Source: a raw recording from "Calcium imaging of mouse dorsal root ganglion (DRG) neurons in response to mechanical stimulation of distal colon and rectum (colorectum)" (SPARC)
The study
Colorectum, spinal nerves and DRGs (T12 to S1) are removed still connected and kept in warm Krebs solution. The colorectum is distended, sheared by fluid flow or exposed to chemicals while a ganglion is imaged, to learn which neurons respond and where they lie.

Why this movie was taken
It is one of many recordings, collected across animals, spinal levels and stimuli. It shows the L1 DRG of a 16-week female, zymosan group. VGLUT2 sensory neurons express GCaMP6f (brighter when calcium rises). The stimulus, read from the file name, is probably graded distension (steps from 15 to 60 mmHg); onset times are not recorded. Top: widefield fluorescence, reduced in size. Bottom: the same field, aligned, each spot's rise over baseline relative to its surroundings (black none, white 4%), lightly smoothed. It hides field-wide changes; movement, focus shifts or debris can also light it up, and rings or crescents are probably dust. The 175 frames run 0 to 34.8 s, one kept in 12, so brief events can be missed. Scale is unknown; the record's frame rate does not fit this file. Only a small share of neurons serve the colon.

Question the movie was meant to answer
Do any neurons in this ganglion change calcium during the recording, and if so where and when?

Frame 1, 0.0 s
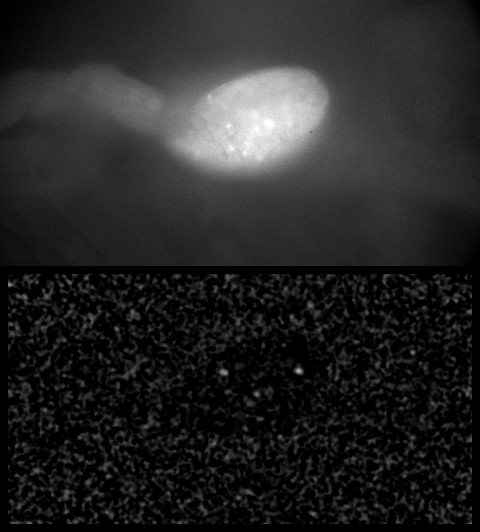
This is an L1 dorsal root ganglion, a capsule packed with sensory cell bodies, still joined to a nerve or root that leaves one end as a dimmer, tapering cord. Each neuron sends one axon branch to the periphery, for a few of them the colorectum, and another to the spinal cord. Stretch opens mechanically gated channels in colonic endings; spikes travel inward and, on invading the soma, open voltage-gated calcium channels, so GCaMP6f brightens within a fraction of a second and fades more slowly. The probable distension steps would ask which somata here listen to the gut. Zymosan is used elsewhere to sensitise colonic afferents.

VGLUT2 neurons already give the ganglion a strong resting glow. Several somata in its central and lower part stand out, which may reflect high expression, resting calcium or shallow depth, not firing. The rise map separates these from change: two compact, soma-like spots, one toward the nerve end and one toward the far end, sit above baseline, with a fainter one between them. These neurons may be spontaneously active, finishing an earlier transient, or simply higher than their baseline because of slow drift or bleaching. One frame cannot decide, nor tie them to distension. Most of the ganglion is quiet.

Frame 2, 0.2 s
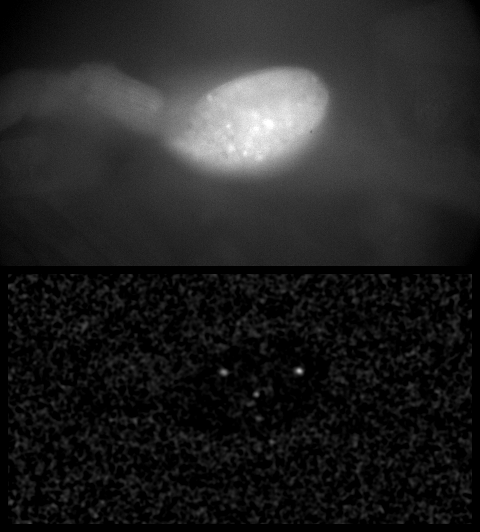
No neuron clearly starts or ends a calcium response in this 0.2 s. The two somata, one toward the nerve end and one toward the far end, stay above baseline in the same places and at much the same strength, while the surrounding speckle reshuffles and weakens. That persistence makes them unlikely to be random noise. The fainter spot between them also holds, so it is probably a third cell; one or two weaker spots toward the lower edge of the ganglion are near the noise and not yet convincing.

A steady level over so short a time fits somata still clearing calcium after earlier spikes, since GCaMP6f signals in cell bodies usually outlast 0.2 s, or neurons firing steadily enough to hold calcium up. It also fits slow drift or bleaching, which would leave early frames above baseline. A fall over the next seconds would fit either clearance or bleaching; a renewed sharp rise would favour firing. Nothing here points to distension.

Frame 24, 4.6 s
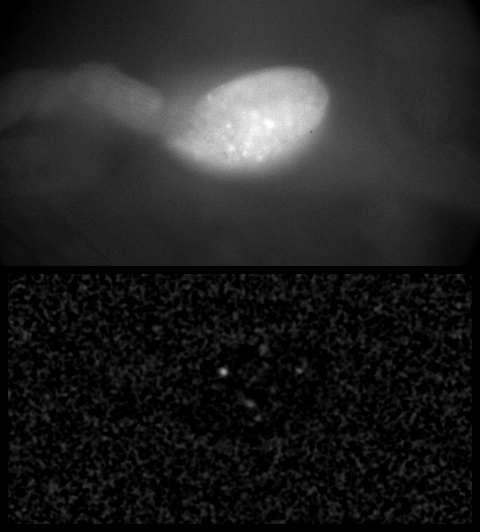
The neuron toward the nerve end has fired again. Its GCaMP6f signal sank into the noise by about 2.4 s, stayed there through 3.6 s, then by 4.4 s returned in the same soma, brighter than at 0.2 s. Slow clearance followed by a jump within 0.8 s fits calcium being pumped out, then a new spike or short burst reopening voltage-gated channels. Bleaching or steady drift cannot produce that rebound.

The far-end neuron is active too, and independently. It brightens by about half to a peak near 0.8 to 1.0 s, dips, rises again near 2 s, and is weak by 4.6 s. Two rises before a multi-second fall fit repeated spiking followed by clearance, and argue against its early signal being mere drift. A fainter, broader spot near the upper edge rises to a peak near 1.8 s, fades, and is weakly back. The central spot I called a probable third cell is near noise by 1.0 s; a different soma beside it now brightens together with the nerve-end neuron. The ganglion is not measurably shifting sideways, so that coincidence is better explained by shared input or chance than by movement. None of this activity is yet linked to distension.

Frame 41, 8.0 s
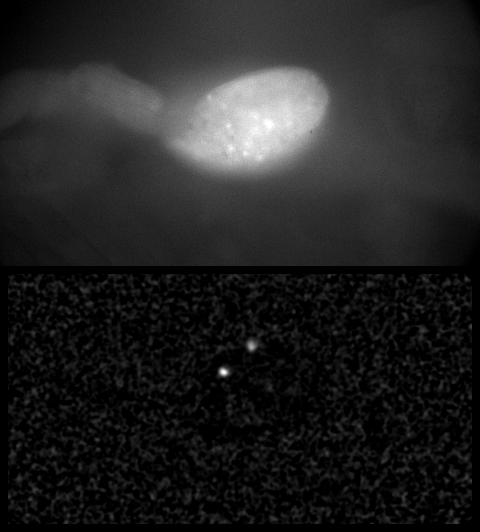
The nerve-end neuron is now firing repeatedly. Its calcium climbs further to a peak near 5.2 s, sinks until 6.8 s, then jumps back by 7.4 s and is still high at 8.0 s. Fast rises and slower falls in one fixed soma fit spikes or short bursts opening voltage-gated calcium channels, with pumps and buffers clearing calcium before the next volley. The cell beside the former central spot also peaks near 5.2 s, but is almost gone by 6.4 s and stays silent when the nerve-end neuron fires again, which argues against fixed coupling between the two.

By 8.0 s another neuron near the upper edge has switched on within 0.6 s, next to the earlier faint spot rather than in it. Its broader, softer signal suggests a larger or deeper soma. The far-end neuron has faded into the noise, completing its clearance.

Near 6.2 s the whole ganglion shifts by about a twentieth of a soma's width. That could be the filling gut pulling on its nerves. The nerve-end volley follows by about a second and the upper-edge response by about a second and a half, but the nerve-end neuron had already fired at 4.4 to 5.2 s, so its activity did not need that event.

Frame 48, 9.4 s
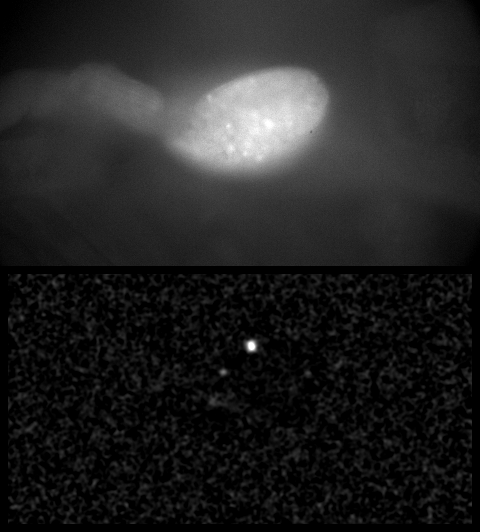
The upper-edge neuron is probably firing a sustained train. Its GCaMP6f signal climbs through 8.2 and 8.4 s and by about 8.8 s is above the map's 4% ceiling, where it stays; in the fluorescence itself the soma is still brightening slowly at 9.2 to 9.4 s, near 7% above baseline. One spike usually lifts GCaMP6f to its peak within about a tenth of a second. A climb this long suggests that each spike lets in calcium before pumps clear the last. The response is now compact and round, which weakens my suggestion of a larger or deeper soma and argues against shifting tissue at the ganglion's edge.

Meanwhile the nerve-end neuron fades steadily, with no visible new jump, as if its volley has ended and calcium is being cleared. The opposite courses of these two show independent activity, not a shared focus change. By 9.2 to 9.4 s a weak spot appears toward the far end, about one soma's width from the neuron that was active at the start, so a neighbouring cell is likelier than that neuron resuming. A diffuse patch forms lower, near the nerve end. The ganglion hardly moves while it forms, which favours a deep, blurred cell. Distension remains unproven.

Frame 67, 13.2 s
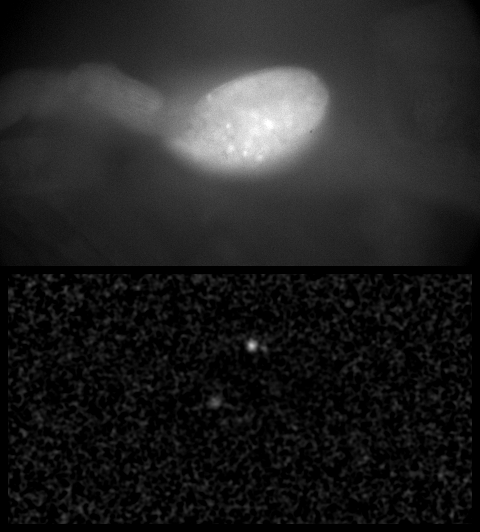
The upper-edge neuron's volley has probably ended or slowed, leaving pumps and mitochondria to clear its calcium. Its fluorescence peaks near 9.6 s and falls slowly from about 10.4 s; it stays above the map's ceiling until about 12.0 s, then shrinks and dims without a new jump. A decline over seconds fits calcium accumulated during a train, although low-rate spikes could be slowing the fall. A weak spot beside it by 13.2 s matches the earlier faint neighbour, probably resuming. The nerve-end neuron sinks almost into the noise by 11.2 s.

The lower patch strengthens at 10.6 to 11.2 s, weakens, then recovers by 13.2 s in the same place, favouring a deep, blurred, intermittently active soma. The second spot, bright only around 10.6 to 11.2 s, lies exactly where a cell fired near 5.2 s, so that neuron has fired again, this time without the nerve-end cell.

The ganglion eases back near 11.0 s, about 5 s after its first small shift, and is displaced slightly again from about 12.6 s. Earlier work with this kind of preparation used 5 s distension steps (PMC6513768), so these shifts may mark the stimulus. The upper-edge neuron's decline begins before the first shift ends.

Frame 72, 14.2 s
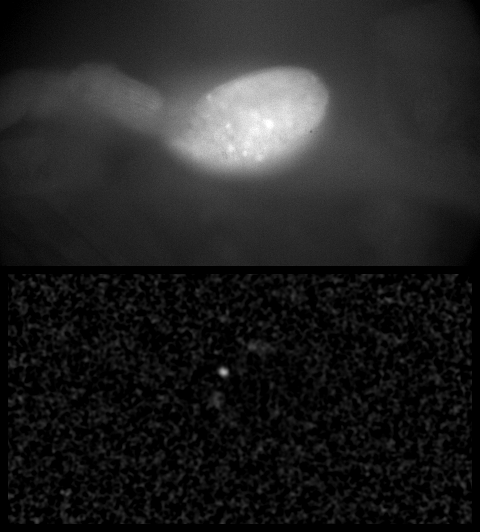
The nerve-end neuron that fired repeatedly earlier starts a new calcium response in the same soma. It is in the noise at 13.6 s, barely hinted at by 13.8 s, clear at 14.0 s and brighter at 14.2 s. That abrupt rise fits a spike or short burst reopening voltage-gated calcium channels. About 3 s of quiet separates this volley from its last, so it fires intermittently rather than tonically.

The upper-edge neuron falls almost to the noise by 14.2 s, supporting the idea that its train has ended and clearance now dominates. The weak signal beside it remains as a broad smear, perhaps a deeper neighbour. The opposite courses again argue against a shared focus change.

The lower patch dims by 13.6 s and is stretched toward the newly active soma by 14.2 s. This weakens my single-soma reading; overlapping deep cells are possible. The ganglion holds the slight displacement it took up near 12.6 s. If that marks a distension step, the nerve-end neuron fired more than a second into it, a loose match for a cell that has also fired with the ganglion at rest.

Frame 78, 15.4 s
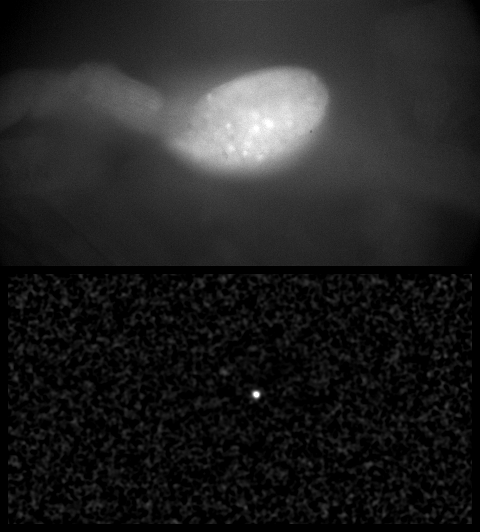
A central neuron has begun what is probably a spike train. Its calcium signal is barely above noise at 14.4 s, clear at 14.6 s, little changed at 14.8 s, then climbs to the map's ceiling by 15.4 s. A single spike's GCaMP6f response would have peaked far sooner, so repeated spikes are probably adding calcium faster than pumps remove it. The signal coincides with one of the somata that glows strongly at rest. Movement of such a bright cell could mimic a rise, but the response becomes compact and round while the similarly bright neighbours stay dark, which favours firing.

The nerve-end neuron fades into near-noise over the same second without a new jump, so its latest volley was brief and clearance dominates. The upper-edge smear and the lower patch both disappear by about 15.0 s. Their joint loss leaves slight movement or focus change possible for those diffuse signals. One cell starting as another stops still looks like staggered activity rather than a common distension response.

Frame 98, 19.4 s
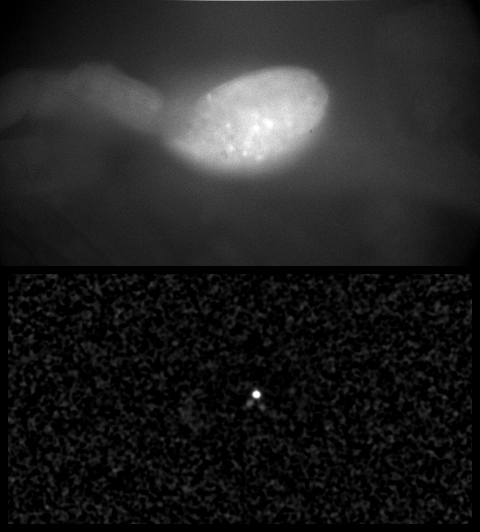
The central neuron is probably still firing a sustained train. Its GCaMP6f signal stays above the map's ceiling for the whole 4 s, and the saturated core widened slightly before levelling off. After one brief volley, pumps should have begun to shrink the signal, as they did in the nerve-end neuron. Continued spike-driven entry fits better, though a large calcium load clearing slowly is possible.

The ganglion now gives its clearest sign of the stimulus so far. It eases back near 17.6 s from the shift begun at about 12.6 s, then near 19.0 to 19.2 s is displaced further than before, by about 6% of a soma's width. Holds of about 5 s with pauses of about 1.5 s fit distension steps pulling on the attached nerves. The central neuron shows no visible dip in the pause, so its train does not follow them closely.

Two weak spots lie beside it. One is present from about 18.0 s, before the shift. The other, by 19.2 to 19.4 s, is the neighbour that fired near 5.2 and 11 s while the central neuron was silent, so it can fire on its own. Colonic inflammation elsewhere increases coupling among satellite glia (PMC4602093), but coupling is not needed here. The nerve-end neuron's residue is nearly gone by 16.8 s.

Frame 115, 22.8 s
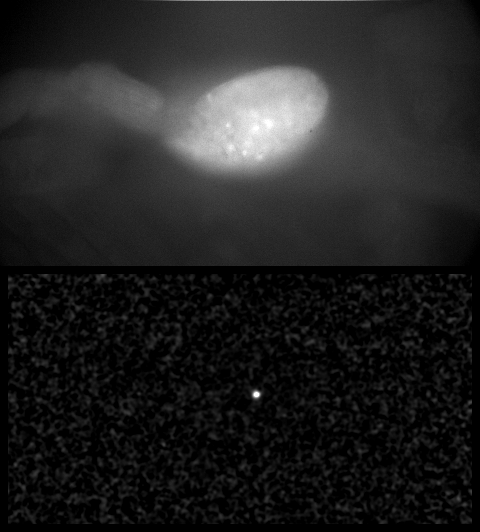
The central neuron still holds a high calcium load, but entry has probably begun to fall behind removal. Its GCaMP6f signal stays above the map's ceiling, as it has for more than 7 s, while the saturated core narrows from about 21.6 s and its edge softens by 22.8 s. That fits a train slowing or ending, with pumps and mitochondria drawing calcium down. The ceiling hides the exact start of the fall, and low-rate firing may be prolonging it.

The ganglion keeps the displaced position it took up near 19.2 s, as expected if a distension step is being held. The central neuron starts to decline within that hold, so adaptation to a maintained stretch could give this course, but its train began well before this shift, and a spontaneous train winding down fits as well.

The brief neighbour seen at 19.4 s is lost by about 20.0 s although the ganglion has not moved back, so its signal was a short calcium response rather than movement. Its brevity beside a steady central plateau gives little support to satellite-glia coupling. A weak spot near the far end, where one showed at 9.4 s, is present around 20.8 to 22 s; no other soma clearly switches on during the hold.

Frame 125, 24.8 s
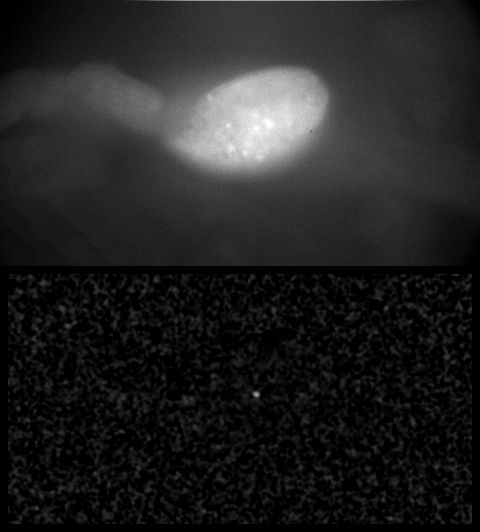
The central neuron has probably stopped firing or slowed sharply, so removal now outpaces calcium entry. Its GCaMP6f signal narrows from 22.8 s, comes off the map's ceiling at about 24.2 s and falls well below it by 24.8 s, with no new jump. Soma and site stay fixed, as expected of clearance rather than drifting tissue.

The speed of this fall helps interpret the long plateau. If the soma cleared calcium this quickly throughout, one early volley could hardly have kept it above the ceiling for some 8 s, so continued spiking through much of that time is the better explanation. The caveat is that in other DRG neurons mitochondria take up large loads and release them slowly, holding a plateau before a late drop.

The ganglion moves most of the way back near 24.2 s, about 5 s after it was displaced, which probably marks the release of a distension step. The central neuron was already declining before that, so release did not start its fall, though it may have added to it. A faint, diffuse patch near the nerve end at 24.8 s is too close to noise to count, and no other neuron takes over.

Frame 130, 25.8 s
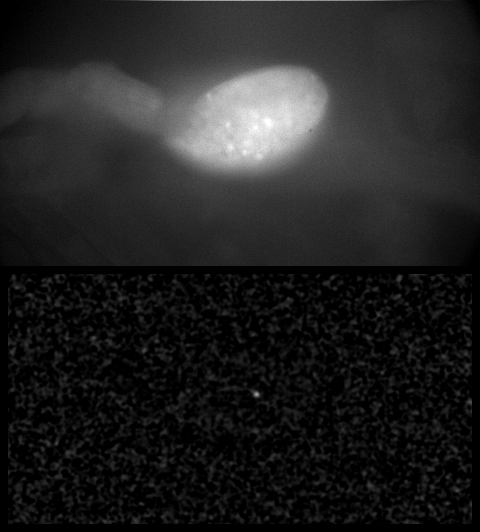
The central neuron's calcium has stopped falling and is holding at an intermediate level. Its GCaMP6f signal, which dropped quickly until 24.8 s, stays in the same compact soma, below the map's ceiling, at much the same strength through 25.8 s, with only small flicker. Clearance alone at the earlier speed should have dimmed it clearly in this second, so some entry or release is probably balancing removal. Low-rate spiking could do this, as could mitochondria returning stored calcium. My suggestion that firing had probably stopped was therefore too firm: slowed firing remains just as possible.

At about 25.6 s the whole ganglion jumps by about an eighth of a soma's width, the largest shift yet and about 1.5 s after the last one was released. It probably marks the start of a stronger distension step. No neuron has switched on by 25.8 s, though 0.2 s is short for a spike to arrive and lift somatic calcium visibly. A faint streak beside the central soma at 25.8 s appears with the jump, so misaligned edges of bright neighbouring cells explain it better than calcium in the axon. The diffuse nerve-end patch is lost by 25.0 s.

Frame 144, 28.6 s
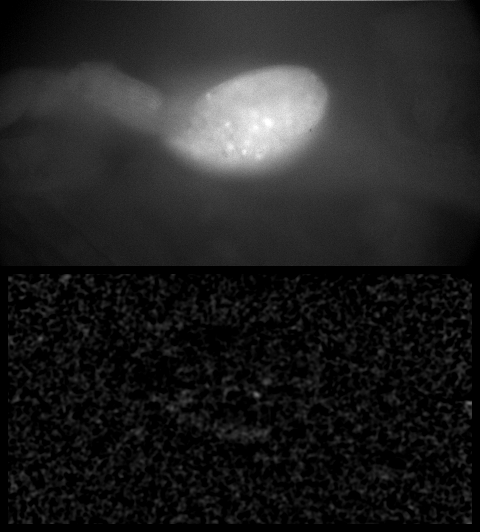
The central neuron's calcium resumes a slow decline, interrupted by one small rise. Its GCaMP6f signal falls to about 26.4 s, steps up at 26.8 s by nearly half, then weakens in the same soma and is only modestly above noise by 28.6 s. The ganglion is not moving at 26.8 s, so the step probably reflects a brief extra calcium entry, perhaps a few spikes, far short of the earlier train.

The ganglion holds the displaced position it took up near 25.6 s. From 26.2 s a faint, broken band follows its nerve end and lower border, an outline no group of firing somata would be expected to make, and the streak near the central soma breaks into curved fragments. Both fit imperfectly cancelled displacement rather than calcium. A weak spot beside the central neuron at 28.6 s lies between brightly resting somata, where movement can mimic a rise, but it strengthens while the ganglion stays still, so a slowly active cell is also possible.

A held pull through the attached nerves is what a strong distension step should produce, and it fits better than perfusion or settling. Even so, no neuron convincingly starts firing at its onset.

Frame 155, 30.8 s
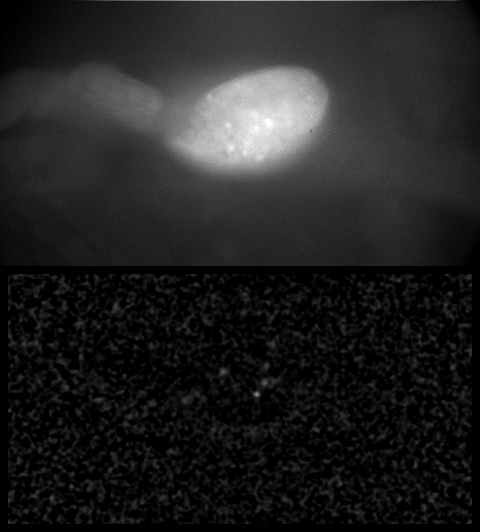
The nerve-end neuron has probably fired a spike or short burst, in the same soma that responded at 14.2 s. It is lost in noise at 30.0 s, clear at 30.4 s and weaker at 30.8 s, as expected of rapid calcium entry followed by clearance. The rise coincides with the ganglion springing back between about 30.2 and 30.6 s, some 5 s after the large displacement, which probably marks the release of a distension step. The response survives correction for that movement, so it is likely real, but one coincidence cannot show that release caused it.

The central neuron's calcium climbs modestly from about 28.4 s to 30.2 s, to nearly twice its low point, and is falling again by 30.8 s. Because the ganglion held still during the climb, renewed low-rate spiking or mitochondrial release is likelier than movement. The spot beside it strengthens to a peak near 30.0 s and outlasts the return, as the movement-like band largely fades. That makes a second active soma likelier than I allowed, although displacement inflated its signal.

Near the upper edge a spot rises weakly at 29.4 to 29.6 s and is then almost lost. It lies beyond both cells active there earlier.

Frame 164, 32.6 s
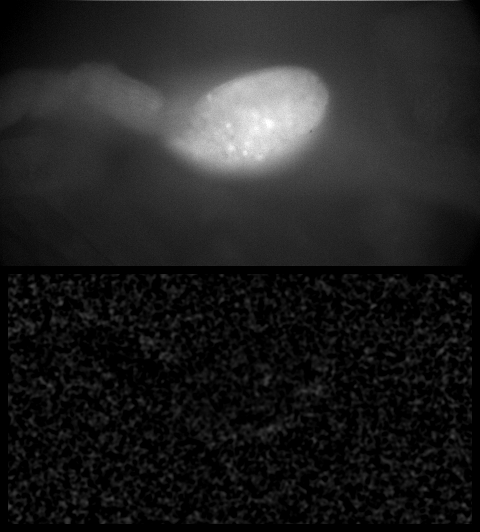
A neuron near the upper edge probably fires briefly, while the central neuron's remaining calcium sinks into the noise. The upper-edge spot's GCaMP6f signal appears by 31.2 s, stays weak and slightly broad through 31.6 s, and is nearly lost by 32.0 s. It lies where the weak 29.4 to 29.6 s signal lay, not at the cells active along that edge earlier, so it is probably one further cell. Such a small rise fits a spike or a few spikes followed by clearance. The nerve-end neuron fades into the noise by about 31.4 s, completing its short response.

The central neuron falls steadily after the ganglion's return and is barely traceable by 32.0 s, as if pumps have at last outpaced any low-rate entry or mitochondrial release. The spot beside it fades more slowly and is still faintly present at 32.0 s, a separate course that favours a second soma. Near 32.4 s the whole ganglion begins to dim slightly and a faint band reappears along its lower border and far end, so a small focus change probably contributes to the last losses. By 32.6 s no soma is convincingly active. No further step-like displacement follows the return near 30.4 s, so the distension series has probably ended.

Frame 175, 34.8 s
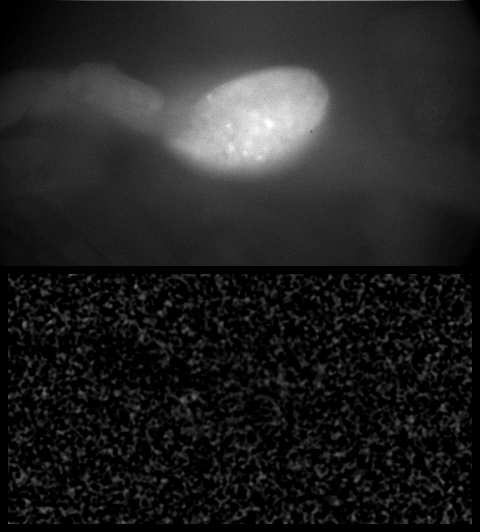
The ganglion ends the recording quiet, with no neuron starting a strong calcium response. The weak spot near its centre at 33.6 and 34.0 s is the one that has lain beside the central neuron since 28.6 s, so it is a lingering signal rather than a new spike response; a slowly clearing soma or a residual focus change could cause it. Another weak spot, at 33.0 s, lies where one flanked the central neuron at 19.4 s and may be that cell firing briefly, now with the central neuron silent. Two specks near the nerve end at 34.8 s are no stronger than the coarser grain of that last frame. From 33.0 to 34.4 s a faint band follows the ganglion's lower border while the nerve reads darker than its edge, an outline that fits slight movement or defocus.

Taken together, at least five neurons changed calcium: the far-end cell at the start, the nerve-end cell in repeated short volleys, a neighbour of the central cell in three brief ones, the upper-edge cell in one train from about 8 s, and the central cell from about 14.6 s. The ganglion's four displacements give probable distension times, and no cell's activity follows them consistently. Independent, perhaps spontaneous, firing fits better, though a stimulus effect on single events cannot be excluded.

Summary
This L1 ganglion holds sensory somata whose peripheral axons carry spikes inward. In DRG neurons generally, spikes reaching the soma open voltage-gated calcium channels, then pumps and mitochondria clear the calcium; GCaMP6f reports that balance. Most neurons showed no detectable response; five were convincingly active, at different times. The far-end neuron was raised at 0.0 s, peaked near 0.8 to 1.0 s and cleared by about 6 s. The nerve-end neuron gave repeated short responses (by 4.4 s, by 7.4 s, 14.0 s and 30.4 s). A neighbour of the central neuron fired briefly near 5.2, 11 and 19.4 s. An upper-edge neuron switched on by 8.0 s, stayed above the map's ceiling from about 8.4 to 12.0 s, and was almost clear by 14.2 s. A central neuron rose from about 14.6 s, stayed above the ceiling from about 15.2 to 24 s, rose slightly again near 26.8 and 30 s, and faded by about 33 s. Repeated spiking probably sustained the long responses.

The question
Yes: a few neurons changed calcium, and the movie shows where and when for the strong ones. The 9.4 s frame shows the upper-edge neuron above the ceiling while the nerve-end neuron fades; at 19.4 s the central neuron is above it and the upper-edge, far-end and nerve-end cells are silent. Fixed, compact sites with opposite courses argue against movement. Stimulus times are not recorded, but the ganglion itself shifts at about 6.2 to 11.0, 12.6 to 17.6, 19.2 to 24.2 and 25.6 to 30.4 s, its sideways displacement roughly doubling each time. Two other probable distension recordings of this ganglion shift in a similar rhythm, whereas a shear recording sways about every 1.5 s. Four 5 s steps match the 15, 30, 45 and 60 mmHg steps of earlier work (PMC6513768), so these are probably the distensions, and the labelled times are probably close. No neuron follows them: the nerve-end cell fired before the first and is silent through the third, the upper-edge cell responded once, and the central cell outlasted a pause. In that earlier lumbosacral study, distension-sensitive afferents kept responding at pressures above threshold. Distension is therefore unproven as the cause here, and unlikely for most events. Weak or brief events may be missed, and no frame shows which cells serve the colon.

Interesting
First, the central neuron may have been active twice. Its faint 0.0 s signal lies at the soma that fires from 14.6 s. It also gave a long plateau, from about 7 to 23 s, in the shear recording, but none in a second probable distension recording from this mouse. It may be spontaneously active or sensitive to something other than stretch. Repeated, time-stamped stimuli with unstimulated controls would tell.

Second, discharge patterns differ: short, repeated volleys in one neuron, a plateau of about 9 s in another. These could be different afferent classes or forms of spontaneous firing, which calcium imaging has shown elsewhere in DRG of inflamed mice (PMC11017743). I am fairly sure of the difference, not of its cause. Recording spikes alongside calcium and comparing saline-treated mice would help.

Third, two weak spots flank the central neuron at 19.4 s. One had fired alone near 5.2 and 11 s, and the other probably reappears at 33.0 s, so both seem to be independent cells. Coupling among satellite glia rises after colonic inflammation (PMC4602093), but nothing here requires it. Stimulating the central neuron alone, with and without gap-junction block, would test it.

